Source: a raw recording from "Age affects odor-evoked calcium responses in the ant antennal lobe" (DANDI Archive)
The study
The authors image odour-evoked calcium signals in the antennal lobe of living clonal raider ants (Ooceraea biroi) and ask whether odour coding differs between ants about two weeks old (nurse-like) and two months old (forager-like). Ants received general odorants, alarm pheromones or paraffin oil solvent; odours were at 3% or 48%.

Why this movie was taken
It is one of many recordings in that comparison, not chosen for what it shows. A 61-day-old worker was given 3% 4-methyl-3-heptanol (alarm pheromone), triggered from 2.4 to 7.4 s. GCaMP6s, in Orco-positive olfactory sensory neurons, reports calcium in their axons in the glomeruli. Right antennal lobe, two-photon; up is lateral, right is anterior, though the picture may be rotated or mirrored. Top row: mean of 4 planes 25-70 µm deep; bottom: 4 planes 85-130 µm. Left: fluorescence; right: dF/F against the first 3 volumes (dark grey no change, brighter a rise, darker a fall). 40 volumes, 1.21 s apart, 0-47.18 s; 0.385 µm per pixel. Only 8 of 33 planes are used, so some glomeruli are missed. Planes were aligned in x and y only: depth shifts can cause flicker or mottling, and bleaching slow dimming.

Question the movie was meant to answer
Does calcium in the glomeruli change around the odour pulse in this older ant, and if so where, when and for how long?

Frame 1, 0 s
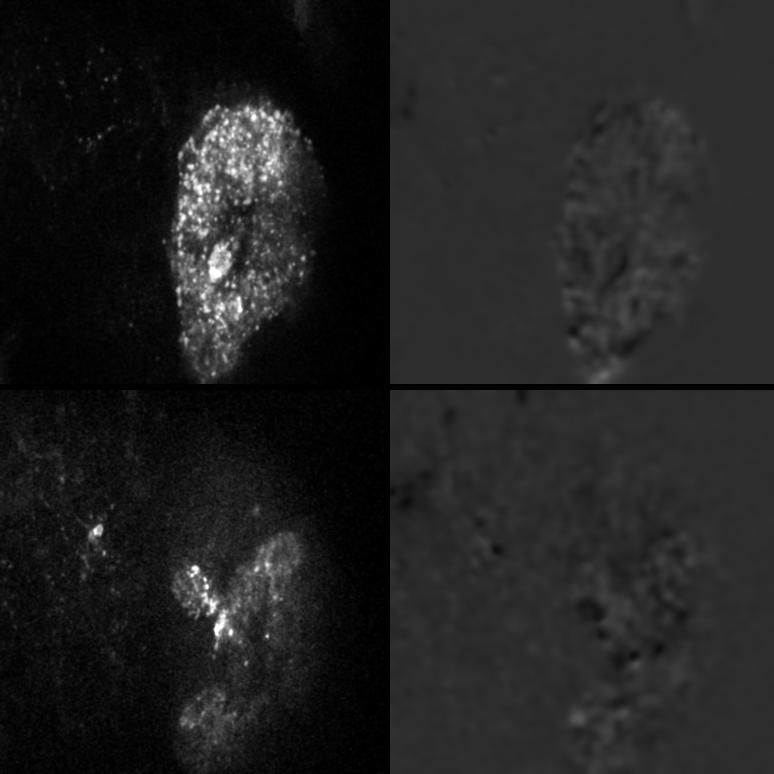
The antennal lobe is the ant's first olfactory relay. Sensory neurons in the antenna pair a chosen odorant receptor with the co-receptor Orco, and their axons converge on glomeruli, where they synapse onto projection neurons and local interneurons. Ants have a greatly expanded receptor family and several hundred glomeruli. When an odour opens the receptor channels, spikes reach the axon terminals, calcium enters and transmitter is released; GCaMP6s reports that calcium on the sensory side only, so the unlabelled downstream neurons stay silent here. The experiment asks which terminals respond to a low dose of an alarm pheromone in a forager-aged worker. In earlier clonal raider ant work, alarm pheromones activated only a few glomeruli.

The axons are now at rest, 2.4 s before the odour is triggered. In the shallow planes their terminals pack a large, punctate mass of neuropil, with one compact, brighter region, probably a glomerulus with denser axons, more indicator or higher resting calcium. Deeper, sparser clusters meet at intensely labelled puncta, perhaps incoming axon bundles. The dF/F stays near zero throughout; its fine mottling, including a slightly raised patch at the medial edge of the shallow neuropil, fits small movements better than glomerular activity.

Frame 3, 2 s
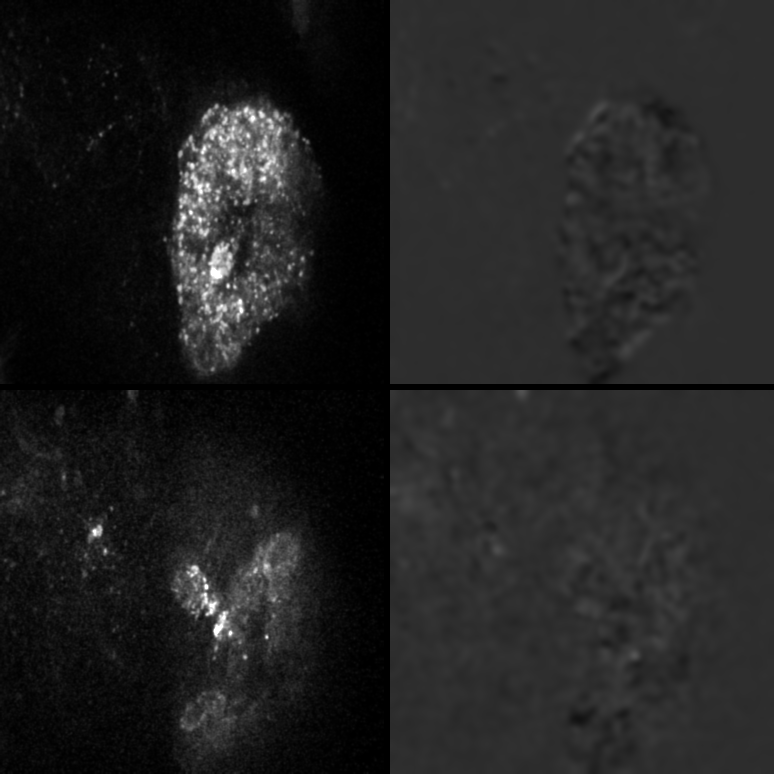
The sensory axons stay at rest up to the moment the odour is triggered: no glomerulus in either depth range gains calcium over these three volumes. The third volume begins at about 2.4 s, level with the trigger. The pheromone probably still has to travel to the antenna, open receptor channels and raise calcium in the terminals before GCaMP6s can report it. The compact bright glomerulus in the shallow neuropil holds its brightness, so its strong signal is a steady property, not a burst of spontaneous firing.

The raised patch at the medial tip reverses to a slight fall by the next volume, while a thin rim beside it rises. Such paired changes along an edge support the earlier reading of small tissue movements. Because these three volumes define the baseline, their dF/F must average close to zero, so the test is whether later changes fill a whole glomerulus and persist.

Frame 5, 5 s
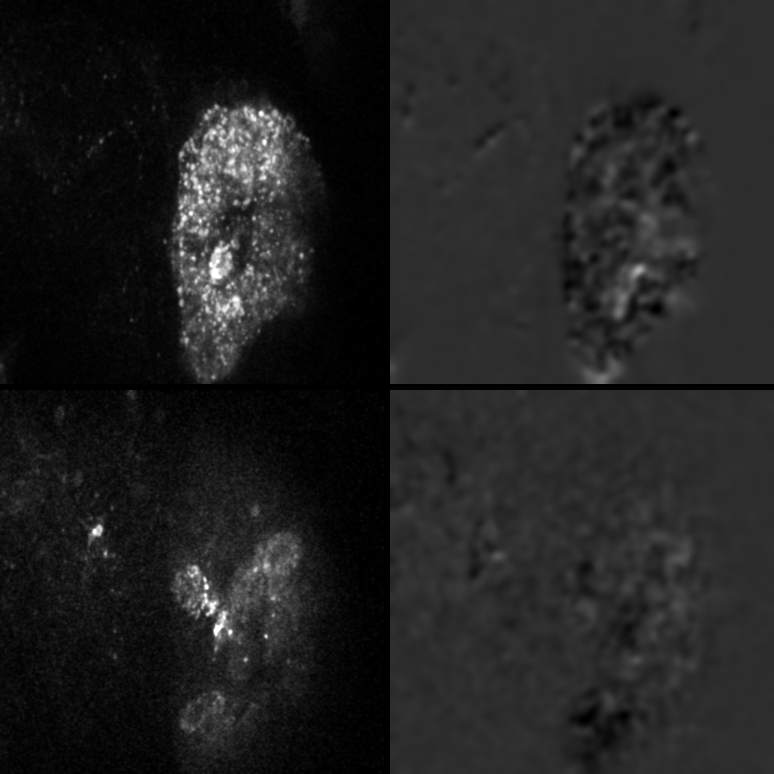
The lobe is moving now that the odour pulse is under way, so any early response of the sensory terminals has to be read through that movement. The shallow neuropil's medial tip extends slightly and gains signal while much of its border loses it, and a thin neurite outside the lobe acquires paired rise and fall along its length. The deep medial cluster darkens, probably because it shifts in depth rather than because its axons lose calcium. The ant may be moving in reaction to the alarm pheromone, but a spontaneous movement would look the same.

There are two main candidates for odour-driven calcium. In the shallow neuropil, a narrow streak medial and anterior to the compact bright glomerulus strengthens from about 4 to 5 s; a weak, diffuse rise in the dimmer anterior part is less distinct. Deeper, the lateral end of the elongated anterior cluster, a rounded glomerulus about 15 µm across, brightens by about 5-8%, most at its anterior edge. All follow the trigger, but the streak does not fill a glomerulus, the deep rise is small and uneven, and the compact glomerulus does not brighten. Persistence in the coming volumes would favour receptor-driven calcium entry; reversal with the tissue would favour displacement.

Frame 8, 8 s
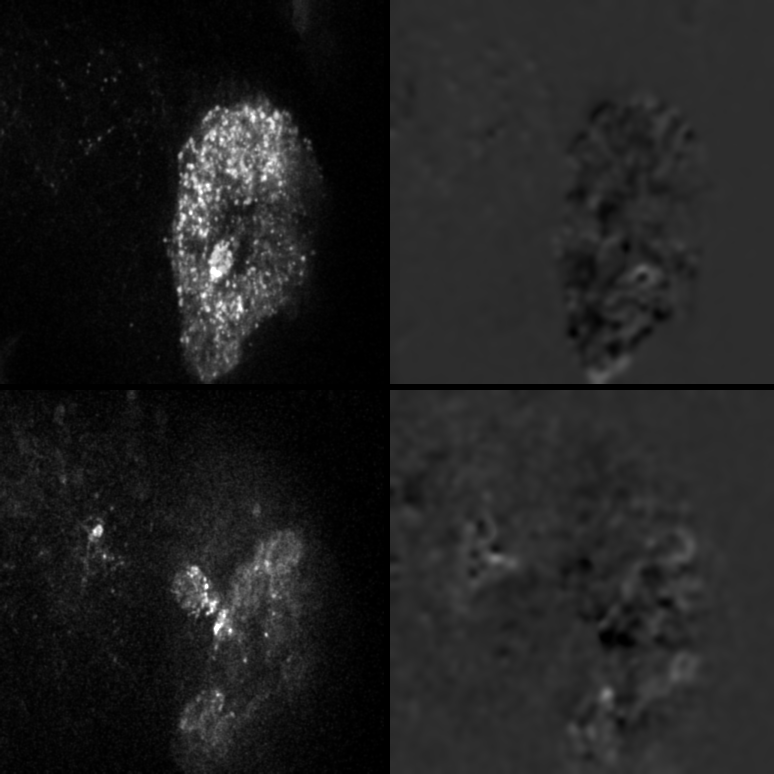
No shallow glomerulus holds a calcium rise as the pulse ends at 7.4 s, but one deep glomerulus stays slightly raised. In the shallow neuropil, the medial limb of the streak overlies a punctate terminal cluster beside the compact glomerulus, which dims between 5 and 8 s. The diffuse anterior rise weakens too, mostly before the pulse is over. The neurite's paired rise and fall fades alongside them, so returning tissue explains much of this, although a brief calcium transient in the cluster remains possible. The streak's lateral end persists, shrinking to a small ring by 8 s.

Deeper, the lateral end of the elongated anterior cluster keeps a rise of about 7% to the end of the pulse, spread around its rim and strongest at its anterior edge. It is the best candidate so far, because it follows the outline of a whole glomerulus and spans most of the pulse. By 8 s, however, its centre has fallen back towards baseline and the glomerulus has shifted about 0.5 µm laterally, so displacement could produce part of the rim.

The deep medial cluster reverses to a patchy rise by 6 s, while terminals near the bright puncta darken. This supports the earlier depth-shift reading over falling calcium, and shows that the lobe has not returned fully to its starting position.

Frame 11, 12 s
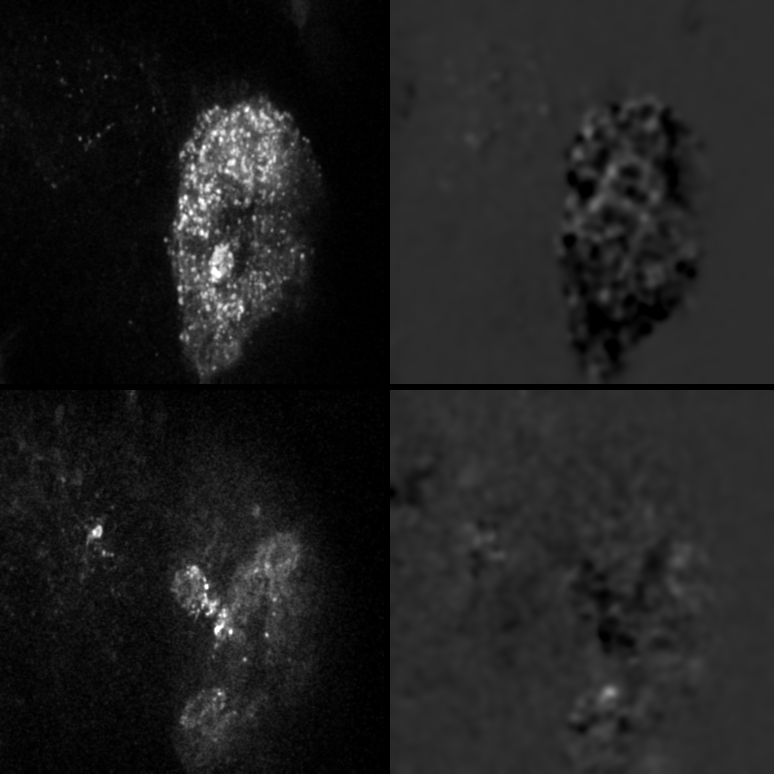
The lobe shifts again after the pulse rather than settling back to rest, and the candidate glomerulus does not hold its rise. Between 8 and 10 s, fine dark patches spread through the shallow neuropil with thin bright seams between them, and much of the pattern holds to 12 s. Bleaching would dim the axons more gradually and evenly. Inhibition from local interneurons can lower terminal calcium, but should affect whole glomeruli; this grain is closer to the size of single terminals, so a depth or shape change is the likelier cause. Two larger patches at the posterior border, already dimming during the pulse, fall to about 20-35% below baseline.

Deeper, the lateral end of the elongated anterior cluster is brightest at 11 s, over 3 s after the pulse, then drops almost to baseline by 12 s. In that one step it moves back about 0.7 µm, so displacement explains the loss better than calcium clearing from sensory terminals, although clearance could add to it. The shallow ring anterior to the compact glomerulus also lasts through 11 s and shrinks to a faint patch by 12 s, as the raised medial tip fades and the medial neuropil darkens. Both remain weak candidates. The deep medial cluster keeps its mixed rises and falls, still consistent with displacement.

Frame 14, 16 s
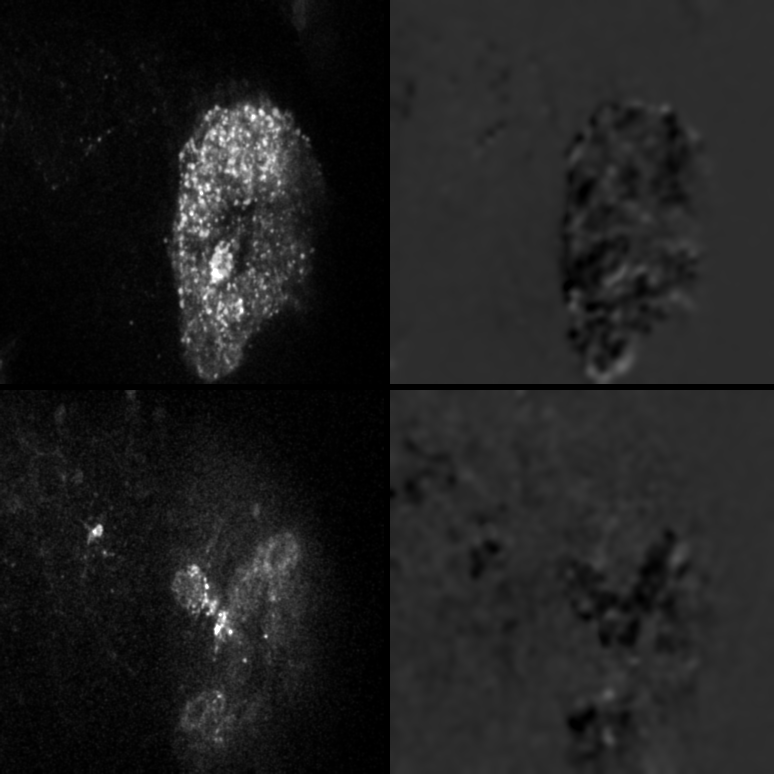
The sensory terminals show no calcium response this long after the pulse; the lobe itself is still moving. The dark grain in the shallow neuropil largely fades within one volume, by 13 s, then returns in a partly different arrangement by 15 s. Changes that reverse this fast, at the scale of single terminals, fit tissue displacement better than inhibition.

By 16 s the medial tip extends again, gaining a thin raised rim around a darker interior, while the neurite outside the lobe darkens. At the same time a weak streak rises just anterior to the compact glomerulus. It is about a third as strong as the pulse streak and some 7 µm from that streak's brightest point, so it shows that tip movement can make such a streak but does not repeat the earlier one. The compact glomerulus itself never gains sustained signal.

Deeper, the terminals near the bright puncta and along the elongated anterior cluster darken further, with a brighter outer edge, and the candidate glomerulus at that cluster's lateral end averages near or below baseline by 16 s. A shift in depth probably explains most of this, with some bleaching possible.

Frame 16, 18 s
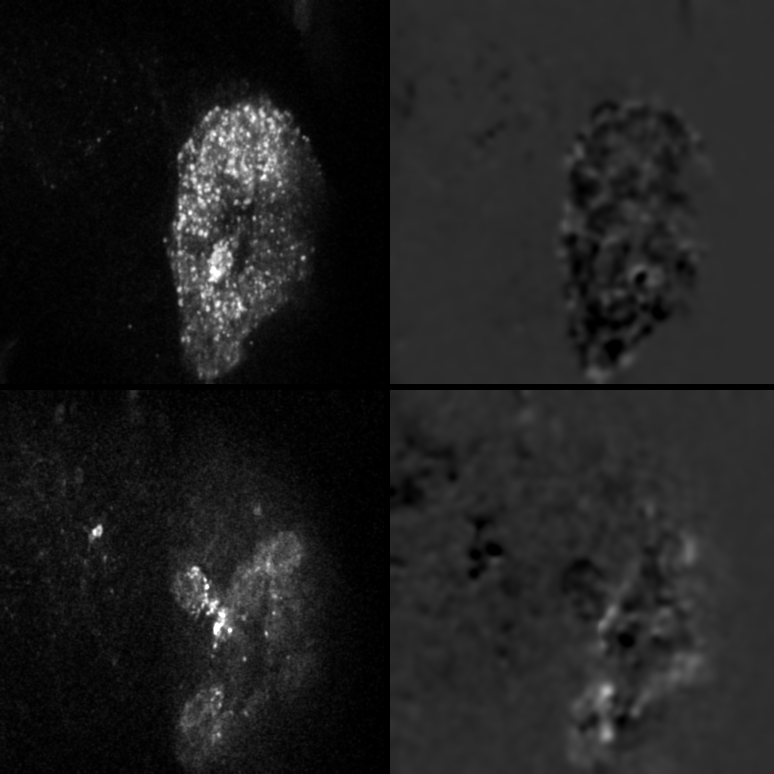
The lobe moves again, about 10 s after the pulse, and the sensory terminals show no convincing calcium response. Deep down, the darkening around the bright puncta and along the elongated anterior cluster largely reverses within one volume, leaving thin raised edges. This argues against the bleaching I allowed for there. In the same step the candidate glomerulus at that cluster's lateral end regains about 5-7%, as much as during the pulse and again brightest at its anterior edge. Its return with the tissue, long after the odour, weakens it as a response. By 18 s the medial cluster and a diffuse band anterior to it have also gained signal, while a small labelled structure far posterior dims. The band lies beneath the shallow neuropil's anteromedial border, which darkens at the same time, so the brain probably tilted and carried some shallow axons into the deeper planes. Slow calcium entry in the medial cluster cannot be excluded, but would not explain the opposite changes elsewhere.

In the shallow neuropil the streak breaks up by 17 s, then a ring around a dark spot sharpens at the same place as the earlier ring. Its return so late, amid movement, weakens that ring as an odour response.

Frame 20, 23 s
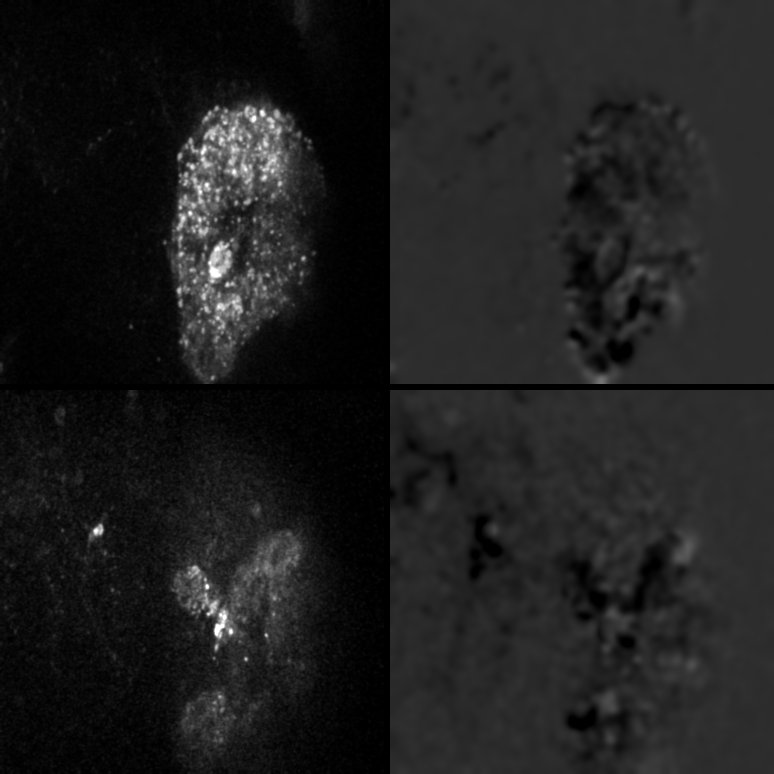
The sensory terminals still show no odour response, and the lobe makes another abrupt shift about 13 s after the pulse. The deep pattern holds through 19 s, then changes within one volume: a dark U forms along the terminals near the bright puncta and up the elongated anterior cluster, while the tissue between its arms briefly gains signal. The medial cluster and the band anterior to it lose much of their rise in the same step. That shared timing weakens slow calcium entry in the medial cluster, which I had left open, and favours displacement. The U softens at 22 s and darkens again by 23 s, so the brain is probably still rocking in depth.

In the shallow neuropil, the dark grain fades from the lateral part by 23 s but persists medially. The compact glomerulus now shows a brighter rim and a faint dF/F outline, but stays about 5% below baseline; it stands out mainly because its surroundings have dimmed further. The pulse streak returns at 22 s over both of its original bright spots, at over half its earlier strength, with no odour present. Such a return amid movement is strong evidence that displacement can produce the streak, so it is not a reliable response.

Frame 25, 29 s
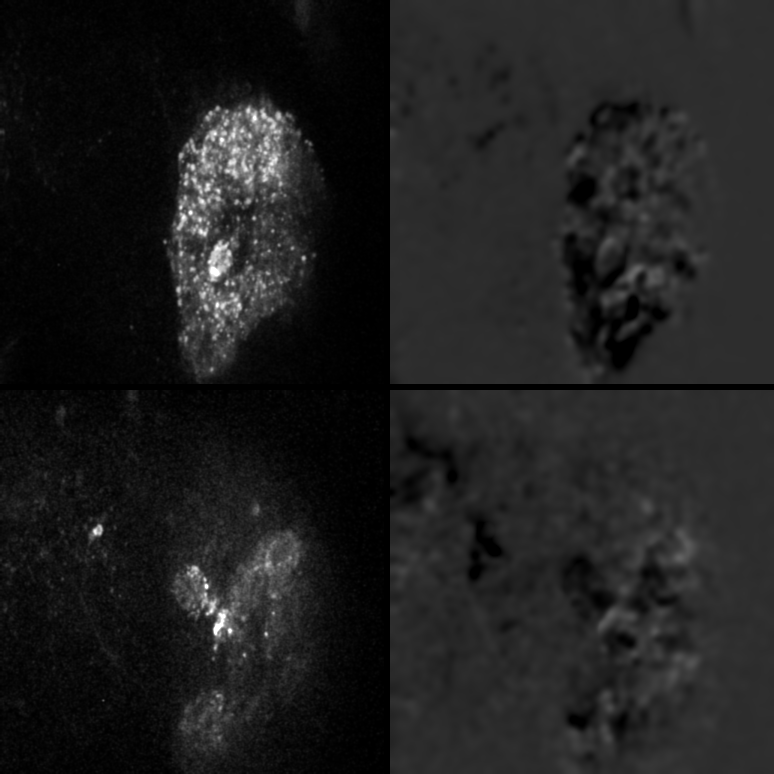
The sensory terminals show no delayed odour response 16 to 22 s after the pulse; the lobe is still rocking between positions. In the shallow neuropil, the dark grain respreads within one volume at 24 s, and the streak anterior to the compact glomerulus peaks again, at about two-thirds of its strength during the pulse and on the same terminals. It collapses in the next volume and flares weakly at 29 s, so these terminals brighten repeatedly without odour. Spontaneous calcium could do this, but the abrupt changes across the lobe at the same moments make a repeated shift in depth likelier. The compact glomerulus keeps a faint outline while remaining below baseline, and the medial tip's raised rim weakens by 29 s.

Deeper, the dark U softens at 24 s and deepens again by 27 s. A thin neurite posterior to the glomerular clusters becomes faintly visible from 24 s, as expected if a different depth is sampled, but its flicker does not follow the U closely. The medial cluster brightens in part from 24 to 27 s, then loses that rise, whereas the small posterior structure stays dark throughout, suggesting a lasting displacement or some bleaching.

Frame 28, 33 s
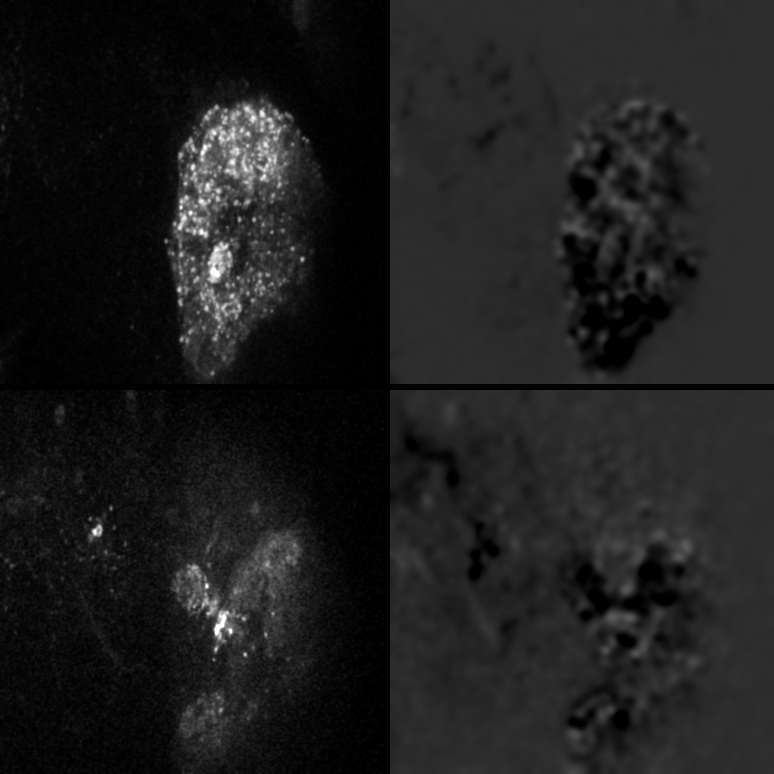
The sensory terminals still show no odour response up to about 25 s after the pulse; the lobe drifts, then jumps abruptly between 31 and 33 s. At 31 s the lateral end of the deep elongated anterior cluster brightens as a small ring, filling its outline more completely than during the pulse. This is the same glomerulus that rose with the odour, now raised at least as much with no odour present, while lying about 1 µm lateral of its starting position. It mostly fades in the next volume as the dark U returns sharply and the tissue between its arms gains signal. This repeats the pattern of the earlier jump, so the brain is probably revisiting a similar position, and displacement can evidently mimic the candidate response. A brief spontaneous calcium rise in that ring cannot be ruled out.

The posterior neurite remains faintly raised through these volumes, so a new depth is probably still being sampled there.

In the shallow neuropil, the medial tip darkens over these volumes and the streak anterior to the compact glomerulus largely disappears with it, while the lateral border turns from dark to slightly raised. Such opposite changes fit tilt better than inhibition or bleaching.

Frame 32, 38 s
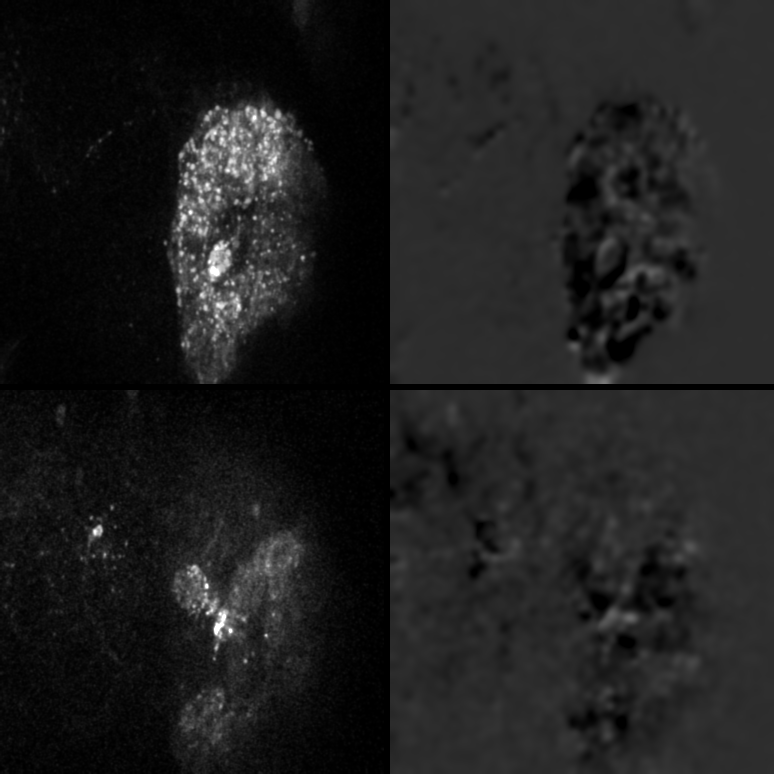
The sensory terminals still show no odour response 30 s after the pulse; the lobe tilts further, then swings back. The medial neuropil darkens to 35 s while parts of the posterolateral border gain signal. At 35 s the shallow neuropil closely repeats the dark patches and bright seams of 12 s. Terminals returning so exactly to an earlier pattern without odour fit a brain revisiting the same depth better than fresh inhibition or calcium entry. By 38 s much of the medial loss has eased, a raised rim lies beyond the medial tip, the lateral border has darkened, and the neurite outside the lobe is visible again in the shallow planes.

The streak medial and anterior to the compact glomerulus returns weakly at 36 to 38 s with this swing. As at 22 and 24 s, it comes with a lobe-wide shift, so the candidate seen during the pulse was probably displacement too. The compact glomerulus regains its faint outline without filling in.

Deeper, the dark U breaks up at 35 s, partly returns and softens by 38 s, while the medial cluster briefly gains signal, then loses it. The small posterior structure recovers partly, which weakens the bleaching I had allowed for there.

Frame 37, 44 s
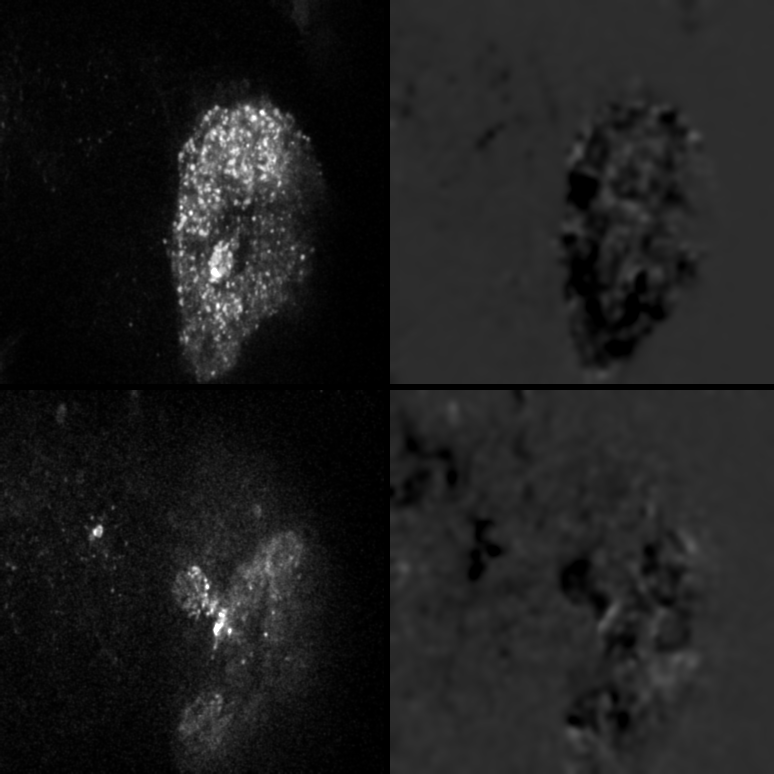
The sensory terminals still show no odour response more than 36 s after the pulse, and the lobe continues to rock. In the shallow neuropil, the streak medial and anterior to the compact glomerulus breaks up at 40 s and is gone by 44 s. Meanwhile the medial tip's raised rim weakens, briefly returns at 41 s and almost vanishes, and the neurite outside the lobe fades. This again links the streak to displacement. The compact glomerulus also loses its outline without brightening.

Deeper, the terminal cluster beside the bright puncta darkens at 40 s, eases at 42 s and darkens again by 44 s. This loss nearly fills the cluster, so reduced calcium is possible, but the cluster's visible outline narrows too, favouring a depth shift. The elongated anterior cluster lightens in part, with raised signal along its anterior edge and medial to it.

The small posterior structure's partial recovery reverses from 40 s. With darkening now widespread in the shallow neuropil and little gain to balance it, some bleaching probably adds to the movement.

